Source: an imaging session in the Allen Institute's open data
# A shift of the eye changes which pictures recruit somatostatin neurons

A somatostatin neuron in a mouse's primary visual cortex ignores a photograph that is flashing over and over. The eye jumps sideways, and the cell answers the next flash with a large burst. Nothing on the screen has changed. With the eye toward one side, this cell brightened by 54% on an average flash. With the eye toward the other, it brightened by less than 1%.

That cell was the extreme case of something widespread among the 21 inhibitory neurons recorded here. Somatostatin (Sst) cells are often described as broad poolers of cortical activity. These ones were particular about which picture they saw and where it fell on the retina. Arousal scaled their responses about twofold, a film drove them hard, and a blank screen left most of them nearly silent. All measurements come from one session in one mouse. The mechanisms offered are interpretations, since no other cell type was recorded and nothing was manipulated.

## The circuit and the experiment

From other work, Sst cells in the upper layers of cortex collect excitation from many surrounding pyramidal neurons and return inhibition mainly to their dendrites. The synapses that excite them strengthen during a train of spikes, so sustained input recruits them best. They tend to prefer large stimuli (Dipoppa et al., 2018, Neuron). They also inhibit, and are inhibited by, a second class of interneuron, the VIP cells, which favour weak stimuli (Millman et al., 2020, eLife).

The cells here lay 275 µm deep, probably in lower layer 2/3, in a five-month-old female. They carried the calcium indicator GCaMP6f and were imaged 31 times a second. Responses are rises in fluorescence, given as a percentage of its resting level, and are an indirect measure of firing.

For an hour the head-fixed mouse watched one of eight photographs flash for 250 ms every 750 ms, and earned water by licking when the picture changed. Occasionally a flash was left out. Five minutes of grey screen came before and after the task, and a 30-second film then played ten times. The mouse had learned the task on other pictures and had seen these in four earlier sessions, so they were recent acquaintances.

She was impulsive. She licked for 86 of 129 changes, but also for 8 of 17 sham changes, and she cut short 82% of trials by licking early. In the last four minutes she stopped working, and 23 of her 43 misses came then. Because early licks postpone the change, one picture could repeat for up to 182 flashes. She also made at least 400 rapid eye movements. Together these habits supplied an unplanned experiment: the same picture, shown many times, on different parts of the retina.

## Each cell answers about two pictures in eight

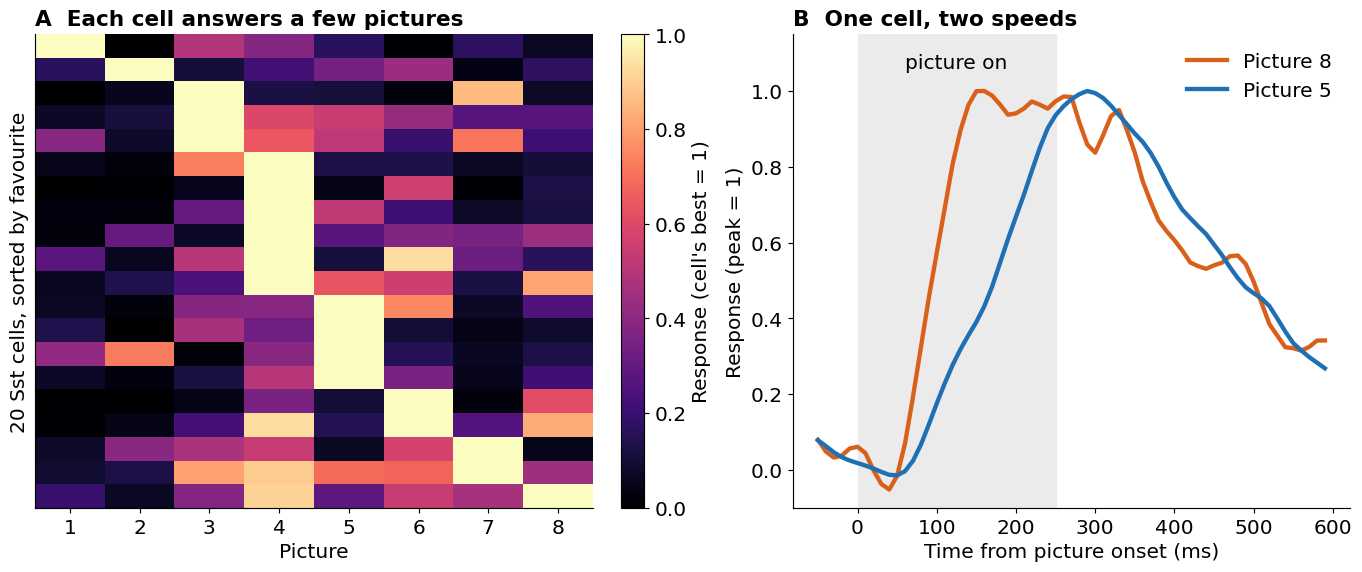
Twenty of the 21 cells distinguished among the pictures. The median cell gave more than half its best response to only two of the eight (panel A). Its favourite, chosen on separate trials, evoked a 12% response, 3.8 times the average of the other seven. Every picture was some cell's favourite, and preferences held between the two halves of the hour (median correlation 0.89). This small population identified the picture on 73% of single held-out flashes, where chance is 12.5%.

The pictures also set the timing. Responses typically reached half their height 139 ms after picture onset, but the cell in panel B took 94 ms for one picture and 172 ms for another. Across cells, stronger responses were no faster than weak ones.

A cell that averaged all nearby activity would share its neighbours' preferences. These cells did so only weakly, with a median correlation of 0.20 between two cells' picture preferences. Each probably draws on its own subset of excitatory cells. The indicator may sharpen the apparent selectivity, because it reports bursts better than single spikes.

## Eye position changes which picture wins

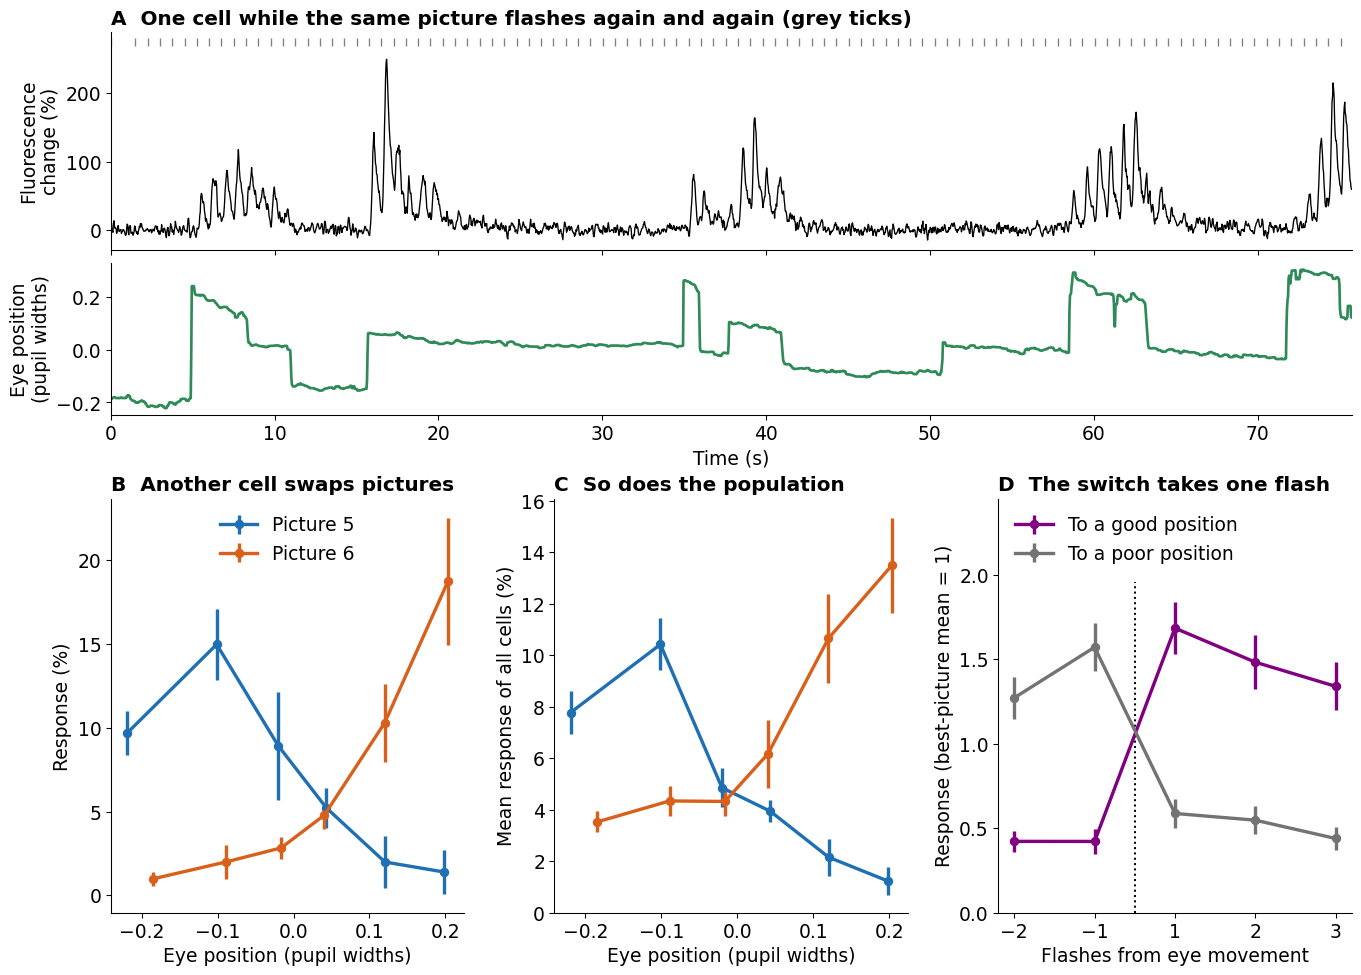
Panel A shows the cell from the opening paragraph through 75 seconds of one repeating picture. Its bursts follow jumps of the eye in one direction, then fade. Eye position is given in pupil widths because it was not calibrated in degrees. The two sides compared below are the outer thirds of the horizontal positions the eye took, about 0.3 pupil widths apart.

Sixteen of the 20 selective cells had a different favourite picture on the two sides, about half of them by a clear margin. When the eye record was slid out of register with the neural record, only three or four changed favourite. A cell's preferences correlated at 0.93 between separate trials with the eye on the same side, and at 0.53 with the eye on opposite sides.

Neighbouring cells tended to shift together (panels B and C show the two clearest pictures, with standard errors). From one side to the other, the population's response to picture 5 fell from 8.8% to 2.4%, declining in 19 of 21 cells. Over the same shift its response to picture 6 rose from 3.8% to 10.8%; 14 cells rose, but three supplied about three-quarters of the increase. Picture 3 gave 7.3% on both sides, and the average over all eight hardly moved, from 5.3% to 5.7%. Eye position thus changed which pictures recruited the cells, leaving their overall recruitment about the same.

The switch was immediate (panel D). After 72 eye movements toward a position that suited a cell, the very next response was four times the previous one. After 78 movements away, it fell to 37%. The difference between sides was still present when the eye had been steady for six seconds or more, so it outlasted the movement itself. It could shrink considerably, though: on its good side, the opening cell gave 72% just after a movement and 30% after a long steady gaze.

The size of the effect varied among cells. In ten, eye position predicted 6–28% (median 12%) of the flash-to-flash variation in responses to the same picture. This was on held-out trials, beyond what pupil size, running, licking, brain motion, repetition and elapsed time predicted. In the others it added less than 5%. The effect survived both omitting and strengthening the correction for background fluorescence. The opening cell gave its 54% response in both halves of the hour, which argues against slow drift.

The likely mechanism is ordinary vision. An eye movement slides the picture across the receptive fields of the excitatory cells that feed this patch, bringing an effective feature in or taking it out. Neighbouring Sst cells look at much the same place, so they gain or lose together. A signal about the eye's position itself should scale all pictures alike, and such a scaling predicted only 4% of the variation in those ten cells, against 12%. Receptive fields were not mapped, so the features responsible are unknown. The consequence is that a cell's "favourite picture" here describes both the cell and where the mouse tended to look.

## Arousal doubles the response and keeps the preference

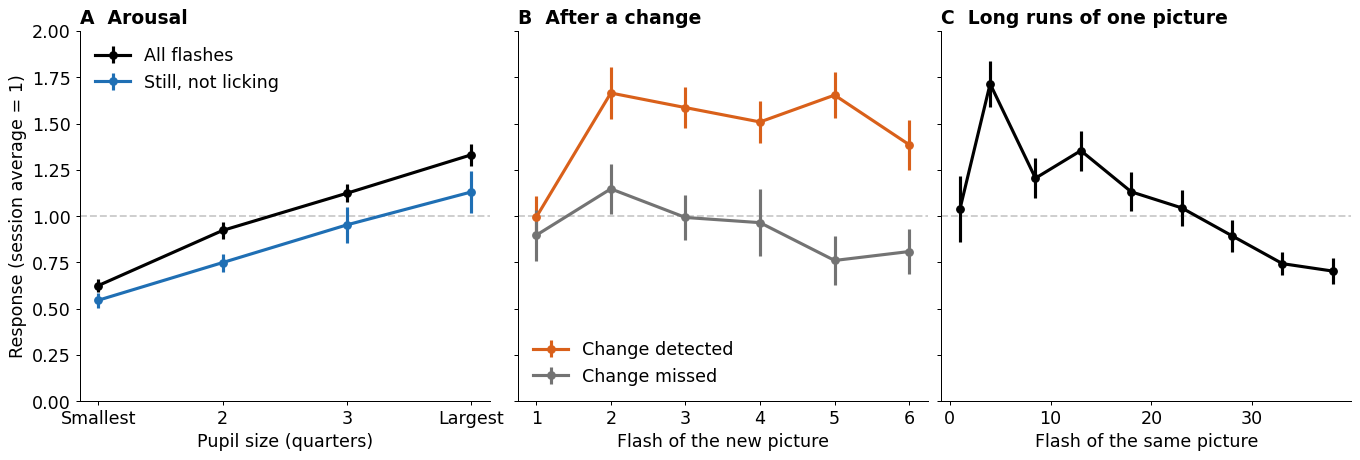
Responses to the cells' effective pictures were 2.1 times larger when the pupil was in its widest quarter than in its narrowest (panel A). All 20 selective cells leaned this way, 13 of them clearly on their own, with ratios from 1.2 to 6.7. The ratio was still 2.1 when the mouse was neither moving nor licking. Running added more: with the pupil wide, responses were about 1.5 times larger during running than at rest.

Unlike eye position, arousal left preferences largely intact (correlation 0.89 between narrow and wide pupil). The population identified the picture on 60% of flashes with the narrowest pupil and 79% with the widest.

Without a picture, arousal had little visible effect. On the grey screen, where the mouse ran for less than a minute in all, movement raised the median cell's fluorescence by just 0.4%. Only two cells clearly followed movement there, rising by 6% and 15%. The same two were the only ones that clearly responded around eye movements on grey, which in head-fixed mice usually accompany attempted head turns (Zahler et al., 2021, eLife).

A well-known model holds that arousal excites VIP cells, which then silence Sst cells. These cells did the opposite, in agreement with reports that running enhances Sst activity during visual stimulation and does little in darkness (Pakan et al., 2016, eLife). They agree less well with Dipoppa and colleagues, who found that running raised most Sst cells' activity even on grey. Probably arousal amplifies the excitatory drive that a picture provides, and without a picture most of these cells stay below the level at which firing becomes visible. A wider pupil also admits more light, which may contribute.

## Responses rise after a rewarded change, then fade

The change of picture is what the mouse must detect, yet the cells did not single it out. Allowing for picture preference, the first flash of a new picture evoked 1.09 times the response to the last flashes of the old one (95% interval 0.86–1.38). That first response was about the same whether the mouse detected the change or missed it.

The second flash evoked 1.55 times as much as the first. This looks like the facilitation expected of Sst cells, but behaviour accounts for much of it (panel B). After detected changes, when the mouse drank and her pupil widened by 12%, the factor was 1.68 and responses stayed high for several flashes. After misses, most of them late in the hour, it was 1.28, not clearly different from no increase. The two outcomes separated clearly over flashes 3–6. Even unrewarded licking at an unchanged picture was followed by a 31% larger response. About half of the second-flash increase remained after allowing for arousal, movement and eye position.

Over longer runs the responses faded (panel C). In 37 runs of at least 40 flashes, flashes 31–40 evoked 42% as much as flashes 2–6. That early peak usually followed a reward, which began 34 of these runs. Measured against flashes 11–20, the late response was 59%, and in the longest runs it fell no further. The pupil narrowed as well, but roughly 60% of the late decline remained after the same allowances. Responses were also larger just after an eye movement than after a long steady gaze, as if a shift brought fresh inputs into play.

No cell responded to the 122 omitted flashes. The flash after an omission evoked 27% less than those before it (95% interval 6–45%), although a longer rest should have helped a fatigued cell. Facilitation may simply lapse during the gap. Lingering inhibition from VIP cells is another candidate: they become active during omissions of familiar pictures in this task (Najafi et al., 2025, iScience), though much less with new ones (Garrett et al., 2020, eLife). The indicator may contribute too, since it responds more steeply when calcium is left over from the previous flash. Among flashes that began near resting fluorescence, the deficit was only 11–15%.

A reasonable guess is that these cells combine a brief build-up, lasting about one flash, with slow adaptation of their inputs over tens of seconds. Both increasing and decreasing Sst responses are known from sustained stimulation (Heintz et al., 2022, Nature Communications).

## A film recruits the population in surges

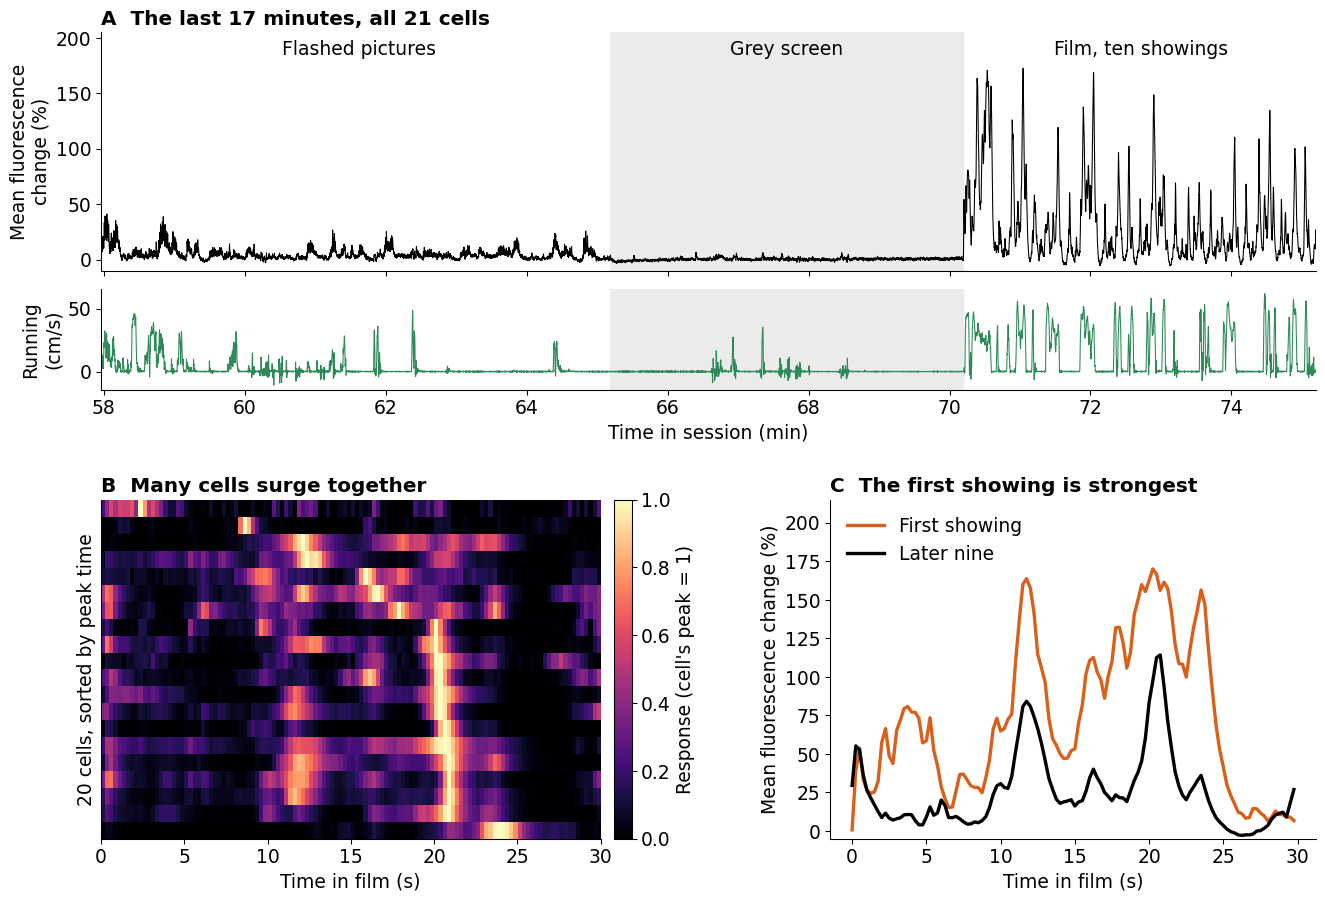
The film drove these cells far harder than the task did (panel A). Mean fluorescence stood 5% above rest during the task and 30% above rest during the film. Averaged over repeats, the median cell reached 88% at its best moment in the film, against a peak of 15% above rest for its best picture. The largest single bursts differed less, by about twofold. Twenty cells followed the film reliably, with a median correlation of 0.93 between the averages of alternate showings.

The cells often surged together (panel B). Twelve of the 21 peaked within the same second, 20 to 21 seconds into the clip, and many shared an earlier surge near 12 seconds. The mouse was running during the later surge on nine of the ten showings, but the earlier surge also appeared on the three showings when she was still at that moment. A few cells went their own way: one that responded clearly to two of the photographs barely responded to the film.

The sixfold difference need not mean a special liking for motion. The mouse was far more aroused during the film, running fast for 34% of the time against 2% in the task. With the mouse still and pupil size similar, the difference shrank to about threefold. That is roughly what would follow from the film filling the screen three times as much of the time. During running, however, the difference was still about sixfold. Nor was uninterrupted input enough, since the population fell back to rest at 25 to 28 seconds while the film played on. Particular scenes probably trigger the surges, and arousal and facilitating synapses enlarge them.

The first showing evoked 2.9 times the average activity of the later nine (panel C), and 2.3 times when only running periods were compared. Sst cells in layer 4 are known to grow more active as a stimulus becomes familiar over days (Hayden et al., 2021, Journal of Neuroscience). The decline here took only minutes, and the film routinely closed these sessions, so it was probably not new to the mouse. The first showing happened only once, after five minutes of grey and with the pupil at its widest, so adaptation and fading arousal cannot be separated.

## Without a stimulus, most cells fall quiet

When the flashes stopped, the cells subsided without a rebound. In the next five minutes of grey, 18 of 21 never rose 30% above rest, a level the median cell exceeded for 19% of the film. The grey period before the task, when the mouse moved more, was a little livelier, but the median cell still produced less than one detectable event a minute.

The small fluctuations on grey bore little resemblance to evoked activity. Pairs that fluctuated together there were no more alike in picture preference (correlation −0.11) or film response (0.10). They were slightly more likely to share flash-to-flash variability (0.23). Visual input may impose the patterns seen during vision, but most signals on grey lay so near the noise that a faint resemblance would have gone undetected.

Two exceptions hint at diversity within the class. The one cell with no picture preference gave brief, sharp transients on grey about as often as during the task, and may be a different type of neuron. And when the film ended, four cells burst to 70–100% above rest within three seconds, including the picture-responsive cell that had ignored the film. This happened once, and what the screen then showed is unknown, so it may have been a response to a new display.

## Neighbours are modestly more alike

Cells less than 100 µm apart had more similar film responses than cells more than 200 µm apart, with correlations of 0.46 and 0.29. The gradient survived stronger background subtraction, and also allowance for some cells being correlated with all the others. Shared flash-to-flash variability showed a weaker gradient, 0.20 against 0.13, that did not reliably survive these checks. Picture preferences trended the same way without reaching significance.

Pairs that liked the same pictures were no more likely to like the same moments of the film (correlation −0.07). A likely reading is that neighbours share part of their excitatory input because they look at overlapping parts of the scene, while eight photographs probe only a little of what each cell prefers.

## What this suggests about the circuit

In this patch of cortex, the picture and the position of the eye shaped which Sst cells responded, and arousal and recent history shaped how strongly. Their output was not measured. If it follows their calcium signals, the dendrites of nearby pyramidal cells receive a pattern of inhibition that is specific to the current view, strongest when the animal is alert, and partly redrawn when the eye moves.

